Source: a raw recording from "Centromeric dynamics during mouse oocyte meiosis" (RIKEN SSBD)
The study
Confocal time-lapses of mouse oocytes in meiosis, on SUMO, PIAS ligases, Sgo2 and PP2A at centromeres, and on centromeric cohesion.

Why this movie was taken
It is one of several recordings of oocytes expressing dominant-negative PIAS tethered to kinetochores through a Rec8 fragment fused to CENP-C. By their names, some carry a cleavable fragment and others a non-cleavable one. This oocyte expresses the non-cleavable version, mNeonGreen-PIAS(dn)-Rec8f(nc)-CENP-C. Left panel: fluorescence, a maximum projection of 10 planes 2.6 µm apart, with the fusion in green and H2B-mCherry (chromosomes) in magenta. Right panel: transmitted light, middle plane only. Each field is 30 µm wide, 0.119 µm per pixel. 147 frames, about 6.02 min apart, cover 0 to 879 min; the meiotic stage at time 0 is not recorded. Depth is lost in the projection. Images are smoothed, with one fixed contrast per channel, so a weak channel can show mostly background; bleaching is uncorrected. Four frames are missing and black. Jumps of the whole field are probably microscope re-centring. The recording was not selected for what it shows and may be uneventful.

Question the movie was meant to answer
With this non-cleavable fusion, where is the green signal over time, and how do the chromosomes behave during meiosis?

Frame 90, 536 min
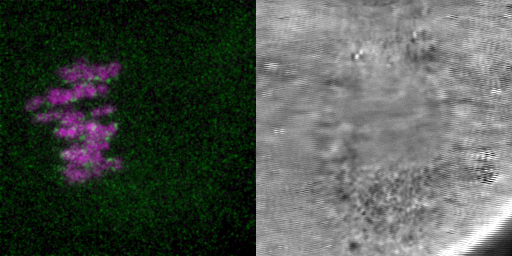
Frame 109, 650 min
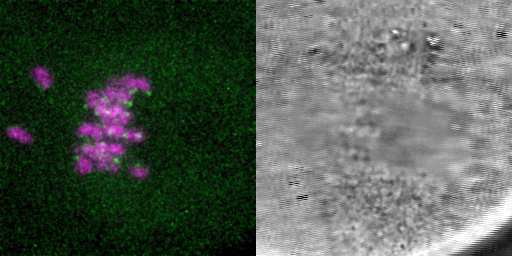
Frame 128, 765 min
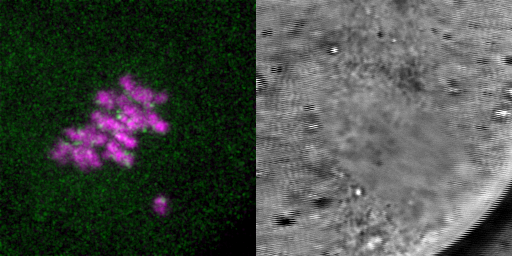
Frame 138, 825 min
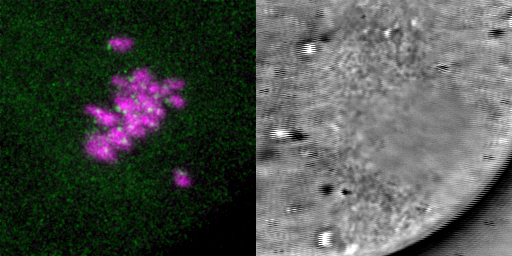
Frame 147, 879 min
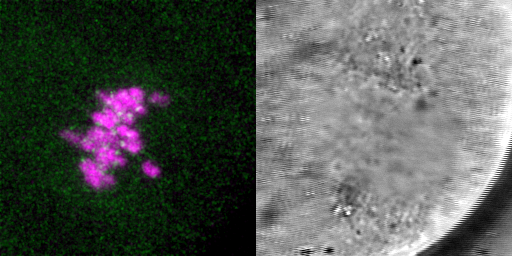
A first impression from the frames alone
Small bodies, possibly single chromatids, repeatedly leave and rejoin the plate during a stable metaphase II-like arrest. The oocyte forms a compact plate by about 536-548 min and never enters anaphase II. From 554 min, small bodies of about 2-3 µm appear off the plate, on both sides by 572 min and up to two per side at 614 min, and some are later reabsorbed. Earlier notes put a typical body at about 3% of visible H2B, nearer to the 2.5% of one chromatid than the 5% of a dyad. If the brightest plate pixels saturate, this fraction would be overestimated, which would favour chromatids further. The delay after plate formation and the presence on both sides suggest that sister cohesion fails under sustained spindle tension. That outcome is opposite to the failure to separate sisters reported in human cells lacking PIASγ. Misaligned whole dyads and imaging stress remain alternatives.

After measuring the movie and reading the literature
Loose small chromosomes around an arrested egg's plate
In one mouse egg arrested before its second division, small chromosome bodies that may be single chromatids kept appearing on both sides of the aligned chromosomes, but their size alone cannot prove it, and eggs given the cleavable version of the protein show them too.

First, what came out against the reading. The cleavable oocytes should be a contrast, but L18 and L56 both have off-plate bodies that are small against their own bivalents (12 of 12 and 4 of 4 tracks below three quarters). Two mass standards of my earlier version were wrong and are withdrawn. The decisive tests, 3D mass, centromere counts and tether-only controls, cannot be run on these files.

What is seen is solid. After anaphase I (about frame 67) this oocyte forms a metaphase II-like plate and does not divide again. Bodies are off the plate in 54 of 60 readable frames from 86 on, up to four together, and on both sides in 35 of 53 from frame 93 (images). They last up to 26 linked frames and mostly carry green signal. Whether each rejoins the plate is less certain, because a body passing above or below the plate looks reabsorbed in projection.

Are they single chromatids? Projection also inflates the H2B share of any isolated body, so I used this movie's own isolated bivalents (true share 5%) as a standard: they read 5.4%. Of 18 stray tracks, 16 read below three quarters of it, where 16% of bivalent observations do. But the median ratio is 0.66, between the 0.5 of a chromatid and the 1.0 of a dyad. Heavier overlap in the edge-on plate would push the truth towards chromatids; dyads of the smallest chromosomes would look similar. Foci do not decide: 12 of 25 bodies have one and 8 have two, and poleward position is not clear. I put chromatids at about 60%, for this oocyte only. In L6 and L17, 4 of 6 and 3 of 8 tracks are small; others are heavier.

The timing argument for failure under tension is weak. Detached bodies of 2.0-2.1% are present at frames 84 and 89, before the stable plate, although they may still be congressing. No pair was seen to split, so the time of separation is untested. Dependence on PIAS(dn) is untested too.

Literature, read last. The source is almost certainly Ding et al. 2018, which I could not open; its title and its citation make premature loss of cohesion the outcome this construct was built to reveal. The nearest paper I opened, PMC12618256, shows up to four single chromatids scattering in live mouse eggs after REC8 degradation. Little is left as new. The contrast with human cells lacking PIASγ compares different systems.

Verdict: a real observation, with identity and cause undecided and no support for a new mechanism.

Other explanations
1) Whole small dyads, misaligned or mono-oriented: about 30%. For: ratio 0.66, two foci in 8 of 25. Against: as many as four together, 16 of 18 tracks low. The rest (about 10%) is a mixture with no majority.
2) Late cohesion failure under spindle tension (the first reader's mechanism): about 8%. For: most strays come after plate formation; scattering in prolonged mitotic metaphase is known (PMC3149067). Against: strays at frames 84 and 89 before the stable plate, and in L6 from about frame 80, though those could be chromosomes still congressing.
3) Imaging stress, culture, or overexpression, as the cause or a contributor, whichever body type: about 35%. For: all 4 usable oocytes, cleavable ones included, show strays. Against: frequency varies 24-90%. No tether-only, uninjected or non-imaged control is available.
4) Noise, splicing or polar-body chromatin: under 2%. Bodies persist up to 26 linked frames, mostly carry green foci and lie in the egg within about 13 µm of the plate.

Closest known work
Nearest opened: PMC12618256 (passages read). Same: live mouse MII eggs with single chromatids leaving the plate, up to four within 1.5 h, and single chromatids at MII after REC8 loss in MI. Differs: direct REC8 degradation, 3D tracking and controls; no SUMO or PIAS. What is left as new here: only the same-looking behaviour under tethered PIAS(dn), probably already in the unread source.
PMC12436617 (passages read): many single chromatids at MII when separase is uninhibited; chromosome spreads; cites Ding 2018.
PMC8629431 (passages read): loss of centromeric REC8 yields single chromatids after MI; different cause.
PMC3149067 (passages read): scattering in prolonged mitotic metaphase; analogy only.
PMC9194678 (passages read): only cites the source.
PMC1762334 (search opening only): human cells lacking PIASγ keep sisters cohered; different cells and global depletion, so not a direct contradiction.
PMC5454377 (search opening only): premature sister separation in MII with maternal age.
Ding 2018: not opened.

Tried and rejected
Dyad standard pooled from frames 66-72: withdrawn, since frames 66-67 contain two sets; single bodies at 67 read 2.2-2.9% where 2.5% is expected for a dyad among 40 (frame is cut by the edge), and 70-72 read 4.5-6.3%. L56 as a dyad-sized standard (4.7%): withdrawn, because against its own bivalents (7.1%) its strays are 0.61, like the main movie's 0.66. Focus count and position: mixed. Absolute H2B: median 69 units in early strays against 86-123 in the telophase bodies, but brightness and focus differ between stages. Saturation: not the cause of the early value. Threshold 0.14 instead of 0.18 gives the same order of movies except for small changes. Needed but impossible here: 3D integrated H2B, centromere counts in fixed siblings, tether-only controls, following one dyad as it splits.

